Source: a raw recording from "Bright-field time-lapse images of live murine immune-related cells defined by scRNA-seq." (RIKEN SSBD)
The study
The depositors filmed single live mouse cells in bright field, then isolated each with an automated cell picker and profiled it by single-cell RNA sequencing, which gave its type. One set covers three cell lines (T cell, leukemia, hematopoietic progenitor); the other covers primary peripheral blood mononuclear cells (CD4+ T, CD8+ T and B cells).

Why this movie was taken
It is one recording of many in the blood cell set, made to pair the images of a live cell with its sequenced type; it was not chosen for any event. It shows one primary CD8+ T cell. Greyscale transmitted light, Nikon Ti2-E inverted microscope, 20x objective, one focal plane; there is no reporter, and brightness is optical contrast that depends on focus. 30 frames, 1 min apart, 0 to 29 min. The field is 32 x 32 µm, enlarged 4x (bicubic) from 100 x 100 pixels, so 0.08 µm per pixel as shown, with fixed contrast and no frames dropped or averaged. The crop appears to be re-centred on the cell in each frame (inferred), so travel across the dish cannot be read. No treatment or stimulus is recorded; medium, temperature and substrate are unknown.

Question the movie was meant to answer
What do the shape, outline and internal texture of this cell look like over 29 min, and do they change?

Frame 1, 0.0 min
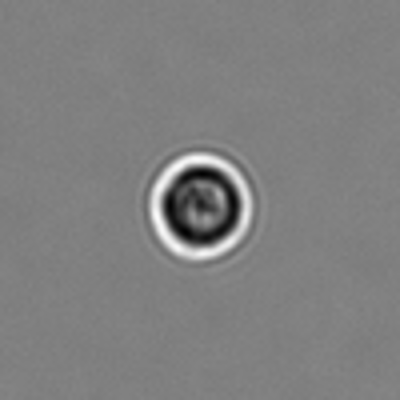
This CD8+ T cell is a circulating lymphocyte of the cytotoxic lineage, which uses its T cell receptor and CD8 to check MHC class I on other cells for foreign peptide. In quiescent mouse T cells, the nucleus is small and round with highly condensed chromatin, mostly at its periphery (PMC11164909); it generally fills most of the volume, leaving a thin shell of cytoplasm with a few mitochondria. A cortex of actin and myosin under the membrane holds the cell round; when chemokine, adhesion or antigen signals arrive, T cells generally break that symmetry, forming a leading edge and a trailing uropod. No stimulus is recorded here, so the movie asks what the cell's outline and interior do on their own over half an hour, before its type is read from RNA.

At the start the cell is rounded, unpolarised and alone. It measures about 6.3 µm across to the inner edge of its bright diffraction ring and 8.7 µm to the outer edge, so its true width lies in between, which fits a small, unactivated lymphocyte rather than an enlarged blast. The outline is smooth and nearly circular, with no protrusion, uropod or bleb, so cortical tension is probably even. The mottled centre probably reflects chromatin clumps and overlying organelles, but bright field cannot separate them, and the broad halo suggests the cell sits away from best focus. The intact edge suggests a live cell, though it does not prove it.

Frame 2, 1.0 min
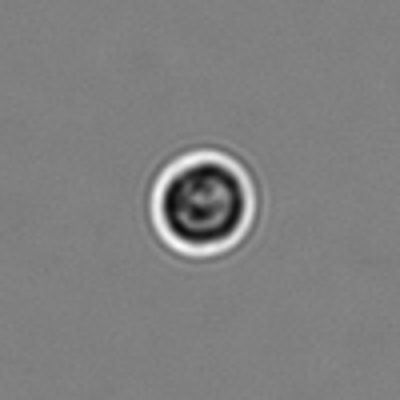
The cell keeps its rounded, unpolarised shape over this minute while its interior is rearranged relative to our view. The central mottling has a new layout: the dark patch near the middle has given way to one nearer one side with a pale arc beyond it, and a smaller dark spot lies opposite. The diameter and the rim are almost the same, so a large focus change is unlikely, though a slight one could still alter such fine texture.

Two causes are plausible. The whole cell may have rolled, since a round lymphocyte that is loosely attached, or not attached at all, turns easily. Alternatively, the nucleus and the organelles packed around it may have shifted inside a still cortex; in T cells that meet antigen, dynein pulls the centrosome across the cell within a few minutes (PMC7817182), so internal movement can be this fast, although no contact with another cell is seen here. One minute between frames is too coarse to tell these apart. The outline is very slightly flattened on one flank, too little to count as a protrusion or the start of polarity.

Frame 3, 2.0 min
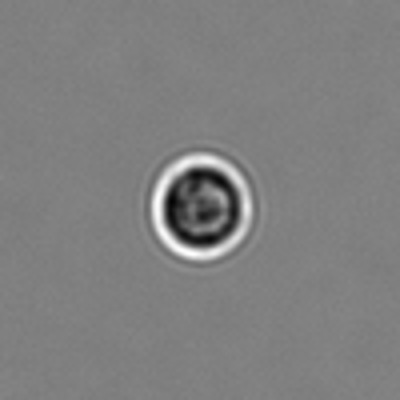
The CD8+ T cell remains round and unpolarised, and its contents move less this minute than in the last. The dark central patch has become fainter and lies more to one side. The smaller spot opposite it is now nearer the cell edge, and the pale arc extends further around one flank. Because a similar layout can be followed between frames, the texture probably reflects structures that persist, such as chromatin clumps or organelles, rather than random flicker.

Both dark features have shifted in the same rotational sense, but by unequal amounts. A slight roll of the whole cell could do this, as could the nucleus turning with its surrounding organelles; the fading could also come from structures moving out of focus. The cell looks narrower by a few tenths of a micrometre along one axis, too little to establish contraction. No protrusion, bleb or uropod has formed, so internal movement still shows no link to migration.

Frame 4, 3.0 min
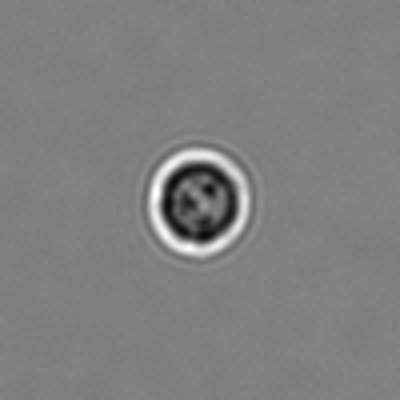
The CD8+ T cell reorganises its visible interior again while staying rounded and almost the same size. Three separate dark patches now surround a paler central band, and the pale arc along one flank has gone. Turning the previous pattern within the image plane would not produce this layout, so the slow, same-sense rotation suggested over the last minute cannot be followed further. The cell may have rolled out of plane, bringing a different face of its nucleus and organelles into focus, or organelles may have moved around the nucleus. The rim looks similar, which argues against a large focus change but not a small one.

The outline is a little less regular, with one flank slightly flattened and a faint corner and notch at the lower margin. Slightly uneven cortical tension or a tiny membrane fold could do this, as could a roll exposing an existing irregularity. With no clear protrusion, bleb or uropod, it is not yet evidence of polarisation.

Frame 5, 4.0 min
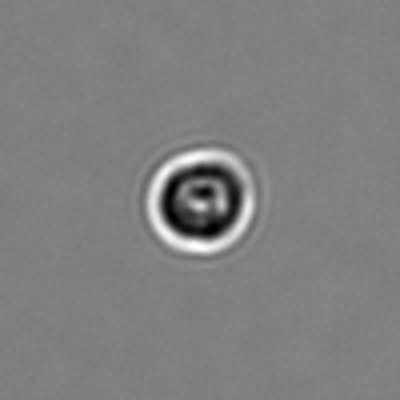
The CD8+ T cell now departs slightly but more clearly from a round shape, as its interior rearranges again. One shoulder bulges gently, with a thinner, dimmer rim there and a flattened flank beside it. The cell is about half a micrometre wider across its formerly narrow axis and about 0.3 to 0.4 µm shorter along the other, so it has become oval rather than larger overall. Uneven actomyosin tension could let the cortex yield at that shoulder while the cell is drawn in elsewhere, but a slightly non-spherical cell showing a new face after a roll would look similar. The faint corner at the lower margin stays in nearly the same place, which weakly favours local deformation over a large roll.

Inside, the three dark patches have given way to one compact patch near the upper side, with bright spots beside and below it. This probably reflects nuclear or organelle repositioning, a partial roll, or a slight focus shift, which could also raise the contrast. The bulge is broad and shallow, without a distinct lamellipodium, bleb or uropod, so it may be early asymmetry but does not establish polarity.

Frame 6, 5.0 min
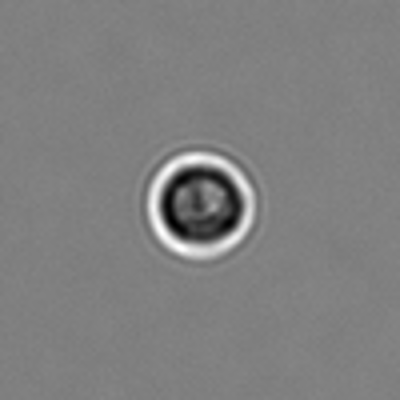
The CD8+ T cell returns to a nearly round outline, so the asymmetry of the last minute did not grow into a leading edge. The shoulder that bulged is now slightly flattened, and a small, blunt corner lies just beside it. Its overall diameter is almost unchanged, so there is no sign of swelling or shrinkage. A brief local yielding of the cortex, pulled back by actomyosin tension, would explain this, but so would a roll that carried a fixed irregularity around the edge. The quick reversal weakens the earlier suggestion of early polarity.

The interior has also lost its strong contrast: the compact dark patch and bright spots have given way to a paler, dome-like area with a faint dark streak and a dim crescent below. The nucleus and organelles have probably turned or shifted in depth, alone or with the whole cell. Chromatin decondensing this fast is unlikely.

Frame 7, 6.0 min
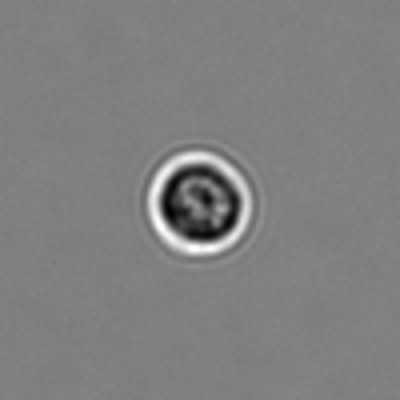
The CD8+ T cell keeps its nearly round, slightly asymmetric outline while its interior regains contrast and takes on another layout. The flattened shoulder is now a little longer and more distinct, and the blunt corner beside it stays in almost the same place. An edge feature that persists while the contents change weakly favours the nucleus and organelles moving inside a fairly steady cortex over a large roll of the whole cell, although a roll about an axis through that corner could also preserve it.

Inside, an oblique dark patch lies under a pale arc, with two bright spots toward the flank below the corner. The patch may be the faint streak of the last minute, turned and brought into better focus, but the identity is uncertain. The cell looks about 0.3 µm narrower along both axes, which a slight focus shift could produce, so it does not establish shrinkage. With no protrusion or uropod, the flattening probably reflects uneven cortical tension rather than polarity.

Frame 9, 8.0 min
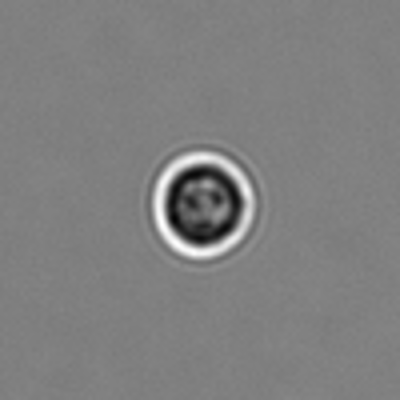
The CD8+ T cell probably turns a little one way and then tilts over the next two minutes, staying unpolarised. At 7 min the internal pattern looks much as before but swung by roughly 25 degrees, and the cell's edge profile matches the previous one best after a similar turn of about 30 degrees. Contents and cortex moving together favours a small turn of the whole cell over a nucleus moving alone. The cell also appears longer by about 0.4 µm along one axis at 7 min and about half as much longer at 8 min; a turn of a slightly oval cell, tilt or focus would explain this, so it is not directed elongation.

Inside, two dark patches lie on opposite sides of a paler band at 7 min. A minute later a similar pair is fainter, nearer the upper side and closer together, about 2.1 instead of 2.6 µm apart, above a dark crescent. Both patches shifting the same way while their spacing shrinks fits a tilt out of plane better than a turn in the plane, though movement of the nucleus or organelles remains possible. The outline does not clearly follow this second step. The blunt corner and the dimmer rim beside it stay on the same flank, and no lamellipodium, bleb or uropod has formed.

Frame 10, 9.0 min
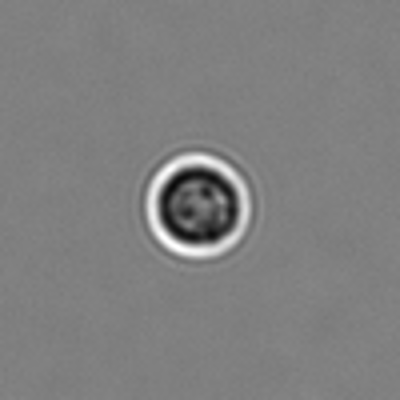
The interior of the CD8+ T cell appears to turn by roughly 35 to 45 degrees this minute, while the cell keeps its size and nearly round, unpolarised shape. The two dark patches seem to persist at a similar spacing of a little over 2 µm, with the line between them now tilted. The dark crescent below and a pale patch near the flank have shifted in the same rotational sense, so several structures probably moved together.

The edge does not follow that turn. The old blunt corner is fainter but stays near its place, and a sharper one appears at the lower margin, on the side opposite to the rotation. This modestly favours the nucleus and surrounding organelles turning inside the cortex, perhaps driven by motors or actomyosin. A tilted roll of the whole cell remains possible, since the corners may form and relax independently. The new corner is only a shallow kink, probably from locally uneven tension, not a protrusion.

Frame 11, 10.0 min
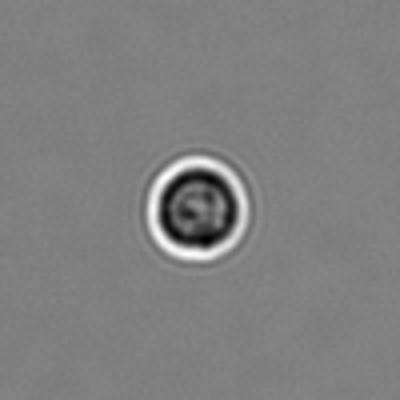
The CD8+ T cell now holds much the same internal arrangement for a second minute, and its contents and lower edge appear to turn slightly back together, against the sense of the last minute. The two dark patches keep a spacing of about 2 µm while the line between them swings back by roughly 5 to 10 degrees. The pale patches on the nearby flank and the lower corner shift in the same sense by a similar amount. A small roll of the whole cell, or a nucleus and cortex turning as one, would explain this. It weakens the last note's preference for contents turning inside a still cortex, though a shift this small depends on where the cell centre is placed. A reversal within two minutes also argues against steady rotation in one direction.

The lower corner has also become more distinct, with a dark spot pressed against it and a flattened flank beside it. A small local yielding of the cortex, or an underlying organelle, could produce this. The cell narrows by only about 0.2 µm, too little to establish contraction. With no extended protrusion or uropod, it remains unpolarised.

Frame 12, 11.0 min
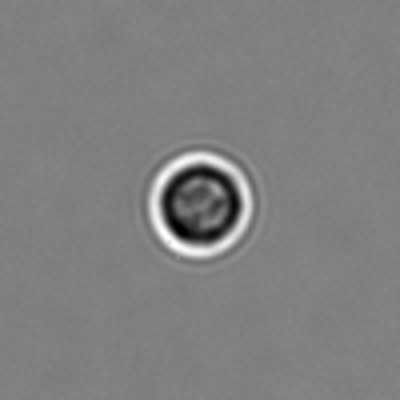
The contents of the CD8+ T cell seem to turn further and faster this minute, while the cell stays round and unpolarised. If the two main dark patches are the same structures, they keep a spacing of about 2 µm while the line between them swings by very roughly 65 degrees, though the patch nearer the upper side is now broader and paler. The dark spot pressed against the lower edge appears to move about 50 degrees around the rim in the same sense. This adds support for a partial roll of the whole cell, or for nucleus and cortex turning together, but the unequal angles also imply tilt or internal rearrangement.

The outline only partly follows. The lower corner has softened but stays near its place, and shallow angles appear elsewhere on the margin, which suggests that local cortical tension is also shifting. The cell is wider by less than 0.2 µm along one axis, too little to establish spreading or swelling, and no lamellipodium or uropod has formed.

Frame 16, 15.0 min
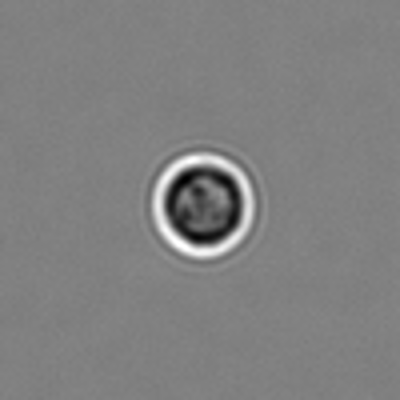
The CD8+ T cell keeps changing its visible interior for four more minutes without polarising, but part of that change is a return to an earlier view. Two dark patches lie on opposite sides of a paler band at 12 and 13 min. The 12 min layout resembles that of 8 min, and the 13 min layout nearly repeats that of 7 min in the same orientation, with patches again about 2.5 µm apart and a similar edge profile. The same structures therefore probably persist, and the cell rocks back toward a face it showed before. Such a return is less expected of free rolling or steady rotation; a loosely tethered cell, or a nucleus that swings and recoils, would explain it better.

The return does not last. A single central patch beneath a pale arc follows at 14 min, then one compact patch near the upper side with fainter ones below at 15 min. Tilting out of plane, the nucleus and organelles shifting in depth, or slight focus changes could each contribute. The cortex shows only shallow corners and flats that change from minute to minute, and the diameter varies by about 0.3 µm or less on either axis. The dark spot at the lower edge has weakened without a protrusion forming there, so it was not an early leading edge or uropod.

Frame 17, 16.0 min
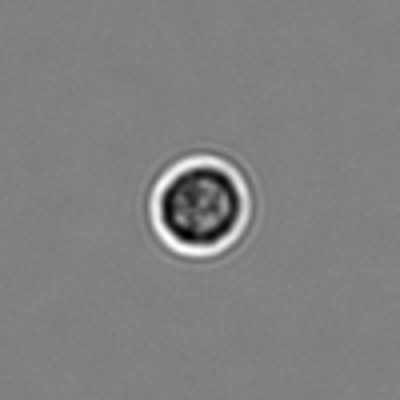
The interior of the CD8+ T cell takes on another layout this minute, probably after a larger turn, while the cell stays rounded and unpolarised. Its three dark patches are not the same shape or distance from the centre as before, so matching them one by one is uncertain. Pairing each with its nearest successor gives turns of about 20 to 40 degrees one way. Comparing the whole texture favours a turn of about 90 degrees the other way, and the cell's edge profile fits that larger turn moderately too. If so, contents and cortex moved together, as in a roll of the whole cell, though neither match is close enough to settle direction or size. The stronger texture could also come from a slight focus change.

A dark spot now lies against the lower edge, where one patch appears to have merged with the darkened rim. The flats along the lower margin and the upper flank could have been carried there by the turn, or formed by locally uneven cortical tension. The cell is shorter by about 0.3 µm along one axis, close to its earlier variation, and no protrusion has formed.

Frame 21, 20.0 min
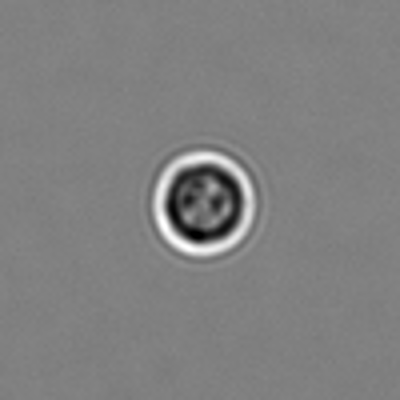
The CD8+ T cell settles into a steadier spell over these four minutes and stays rounded and unpolarised. By 17 min its contents and its edge profile swing together by about 20 degrees, as in a small roll of the whole cell, and then nearly stop. A dark patch on one flank can probably be followed in every frame within about 20 degrees. The patch opposite it shifts with the first swing, darkens by 19 min, then seems to move about 35 degrees around the centre and partly split by 20 min. In that last minute one side moves while the other holds, which does not fit a simple in-plane roll; organelles shifting around the nucleus, or a slight tilt, fit better.

The dark spot at the lower edge is lost by 18 to 19 min, then reappears at 20 min close to its 17 min site. An organelle near the cortex, or a small fold, moving in and out of focus could explain this. Between 17 and 18 min the edge keeps nearly the same profile, so the cortex also holds still when the contents do. Shallow corners and flats still come and go later, and the diameter varies by only about 0.3 µm on either axis, so there is no clear spreading or contraction.

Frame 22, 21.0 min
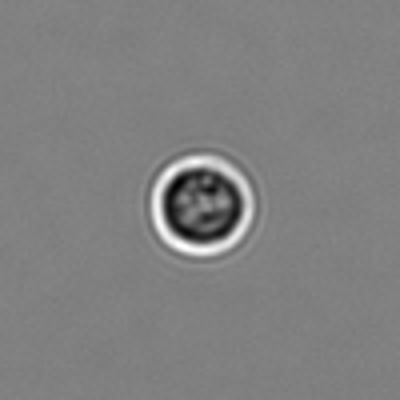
The CD8+ T cell turns abruptly this minute, ending the steadier spell of 16 to 20 min, yet it stays rounded and unpolarised. The flank patch has left its place. A compact dark patch now lies near the upper side, with a fainter, elongated one below the centre, again a little over 2 µm apart. The texture as a whole matches the previous minute best after a turn of about 60 degrees, in the same sense as the turn at 11 min, with the flank patch becoming the lower one. The dimmest stretch of rim moves by about the same angle in the same sense, from one upper flank to the other shoulder. Contents and rim turning together favours a roll of the whole cell, although the changed patch shapes imply some tilt as well. A jump after quiet minutes fits a loosely held cell that rolls intermittently.

The dark spot at the lower edge has faded, and the detailed outline follows the turn only poorly, so some local reshaping of the cortex, or a new face coming into view, is also likely. The upper shoulder is flatter, and the cell is about 0.3 µm shorter along one axis, within its earlier variation. No protrusion or uropod has formed.

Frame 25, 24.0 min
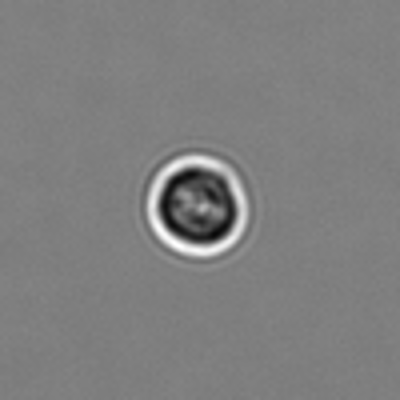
The CD8+ T cell turns once more as a unit and then slows, staying rounded and unpolarised. If the upper and lower dark patches are the same structures throughout, the line between them swings by roughly 25 degrees by 22 min, continuing the sense of the last turn. The edge profile turns with it by a similar 35 to 40 degrees, carrying the flattened shoulder along. Contents and cortex moving together favour a partial roll of the whole cell. The turning then stops: by 24 min the line has drifted back by about 10 degrees, with a spacing of about 2 to 2.3 µm. The interior is not fully still, since the upper patch stretches into a curved streak and the mottling changes between 22 and 23 min, so some tilt, rearrangement or focus change continues.

After the turn, the cortex deforms locally. The shoulder shows a faint notch at 23 min and by 24 min has become a longer, straighter, very slightly concave flat between two blunt corners. The flat deepens when the cell has mostly stopped turning, which suggests locally uneven tension rather than a fixed shape brought into view. The diameter is almost unchanged, and no protrusion or uropod has formed.

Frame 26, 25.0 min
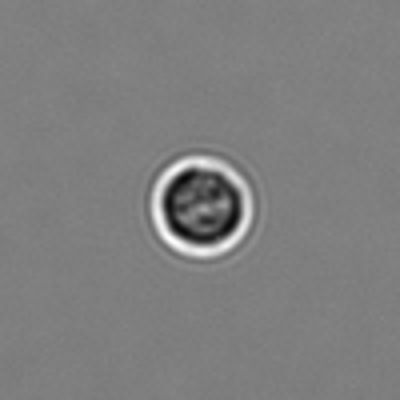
The CD8+ T cell turns slightly this minute, with its contents and cortex probably moving together, and it stays rounded and unpolarised. The dark patches can be followed, moving by roughly 5 to 15 degrees in the same sense around the centre, against the sense of the turn at 22 min. The upper and lower ones keep their spacing of about 2.3 µm. The flat on the upper shoulder and the blunt corners at its ends also shift in this sense, by about 15 to 20 degrees. A small roll of a loosely held cell explains this more simply than a nucleus turning inside a still cortex. The unequal angles leave room for some reshaping of the cortex or a slight tilt.

A sharper kink appears at the inner edge of the rim near the top, perhaps from a small fold or uneven tension, so the cortex is still deforming locally as the cell turns. The diameter is unchanged, and no protrusion or uropod has formed.

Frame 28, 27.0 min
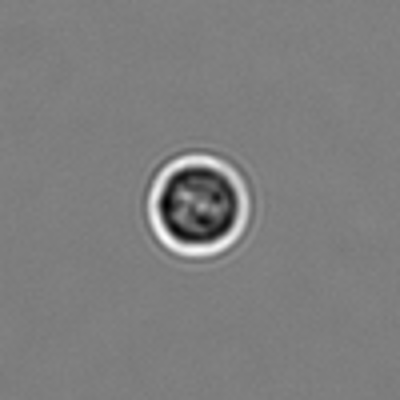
The contents of the CD8+ T cell swing a little further and then back while its cortex rounds up again. At 26 min the internal pattern continues the turn of the last minute by about 10 degrees. By 27 min it reverses, and the texture as a whole matches best after a turn of roughly 25 degrees the other way. The upper dark patch moves back more than the lower one, which over the two minutes ends almost where it began, so some tilt or internal shifting accompanies the turn; the two stay about 2.2 µm apart. The third patch is lost, perhaps against the darkened rim. The result is a layout close to that of 24 min, so the cell or its contents appear to rock rather than to turn steadily.

The cortex does not return with them. By 26 min the flat on the upper shoulder has become shallow and the sharp kink near the top has gone, and at 27 min there is no flat on that shoulder even though the contents are back in their 24 min arrangement. The flat was therefore not a fixed irregularity carried with the contents; actomyosin tension probably smoothed it. Shallow new corners appear by 27 min on the opposite flank, without a protrusion or uropod. The diameter is unchanged.

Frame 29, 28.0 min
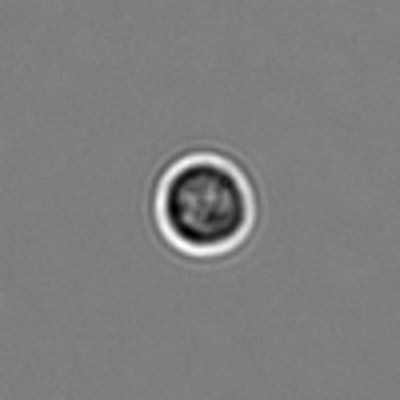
The CD8+ T cell deforms again on one flank as its contents spread unevenly, but it stays unpolarised. The flank nearest the upper dark patch has flattened, with a dimmer rim and a blunt corner below, while the side that had shallow corners at 27 min has smoothed. Locally uneven cortical tension could produce this, as could a roll that exposes an irregular face.

If the upper patch is the same structure, it has moved outward by almost 1 µm to lie against the flattened edge, turning about 20 degrees around the centre. The lower one turns roughly 10 to 15 degrees in the same sense and fades. Their spacing grows from about 2.2 to 3 µm, so rigid in-plane turning does not fit. A tilted roll could separate them in projection; an organelle moving toward the cortex is also possible. The upper spot looks faintly ring-like, but it is only about 1 µm across, near the limit of what this recording resolves, so it does not identify a vesicle. The diameter is nearly unchanged, and there is no protrusion or uropod.

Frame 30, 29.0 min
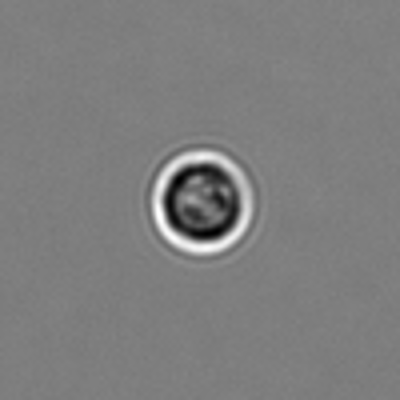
The CD8+ T cell ends the recording rounded and unpolarised, with another large, uneven interior rearrangement. If the two dark patches are the same pair, both moved around the centre in the same sense, the upper by roughly 40 degrees and the lower by about 60, while their spacing fell from about 3 to 2.3 µm. A tilted roll, or a nucleus turning with shifting organelles, fits better than in-plane turning, but the texture changed so much that a turn the other way cannot be excluded. The ring-like spot near the cortex is no longer seen.

The blunt corner has smoothed, but a dim-rimmed flat remains on the upper shoulder instead of following the contents, weakly favouring internal movement. The diameter is almost unchanged from the last minute.

Over 29 min the interior was repeatedly rearranged, partly by turning back and forth to layouts seen before, while flats and corners came and went without a lasting protrusion or uropod. The mean diameter fell slowly by about 2 to 3 percent, but the halo thinned as well, so a gradual focus drift is as likely as slight shrinkage. The round, unpolarised form fits a resting lymphocyte. In some minutes contents and edge turned together, which favours whole-cell rolling; in others internal motion remains possible, and viability is unproven.

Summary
A resting CD8+ T cell circulates ready to test MHC class I for foreign peptide. It is generally a round cell, mostly nucleus, held in shape by a contractile actomyosin cortex until chemokine, adhesion or antigen signals polarise it. No stimulus is recorded here, and this cell, between 6.3 and 8.7 µm across depending on where its edge is placed in the halo, never visibly polarised. Its interior was rearranged repeatedly, partly by turning back and forth. It turned one way at 9 min and the other way at 10 to 11 min, and by 13 min it nearly repeated the layout of 7 min. It was steadier from 17 to 20 min, turned by about 60 degrees at 21 min and further at 22 min, slowed to 24 min, rocked back to a similar layout at 27 min, and changed strongly again by 29 min. The cortex formed shallow bulges, flats and corners, notably at 4, 24 and 28 min. These stayed small or relaxed, probably through uneven tension and recoil, though rolling could also expose or hide them. At about 7, 17, 22 and 25 min the contents and the edge turned by similar angles, which favours rolling of the whole cell; in other minutes the edge did not follow, and nuclear or organelle movement, tilt and slight focus changes could not be separated.

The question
The movie answers the question partly. It answers clearly for overall shape: the cell is nearly round and similar in size at 0, 5, 11, 21 and 29 min, with changes of only a few tenths of a micrometre in most intervals and no lasting protrusion, bleb or uropod. Mean diameter fell slowly by about 2 to 3 percent, but the halo thinned too, so focus drift could explain it. The outline changes slightly, as in the flattened shoulder at 5, 21 and 29 min. The internal texture clearly changes, from central mottling at 0 min to a pale dome at 5 min and differently placed dark patches at 11, 21 and 29 min, yet some layouts recur. What causes those changes is only partly answered, because one focal plane and one-minute intervals cannot identify the structures or how they moved.

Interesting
First, internal layouts came back in the same orientation: 13 min nearly repeats 7 min, and 27 min resembles 24 min. The dark patches, usually 2 to 2.5 µm apart, therefore probably are lasting structures, such as chromatin clumps or organelles near the nucleus, and the cell rocks rather than rolling freely. Confidence is moderate for 7 and 13 min, because the edge profile matches as well, and lower for 24 and 27 min, where it does not. Low-dose DNA and mitochondrial dyes, imaged alongside bright field, would identify the patches.

Second, the interior alternated between quiet spells and jumps. A weakly tethered cell rolling intermittently fits the jumps at 21 and 22 min, when rim or edge features turned with the contents; bursts of motor activity could explain steps that the edge did not follow, as at 9 min. Imaging a surface bead and a nuclear dye every few seconds in z-stacks, with and without blebbistatin or nocodazole, would separate these.

Third, the upper shoulder was flattened or dim-rimmed at 4 to 5, 21, 24 and 29 min. This is weak evidence for a softer cortical region, because the rim is dimmer on that side averaged over the whole movie, and other cells of the set each show a lasting dim side of their own, which suggests uneven illumination. The flat of 21 to 25 min is better supported, since it shifted with the contents, deepened at 23 to 24 min and then relaxed. Round beads in the same field and live F-actin imaging would test this.

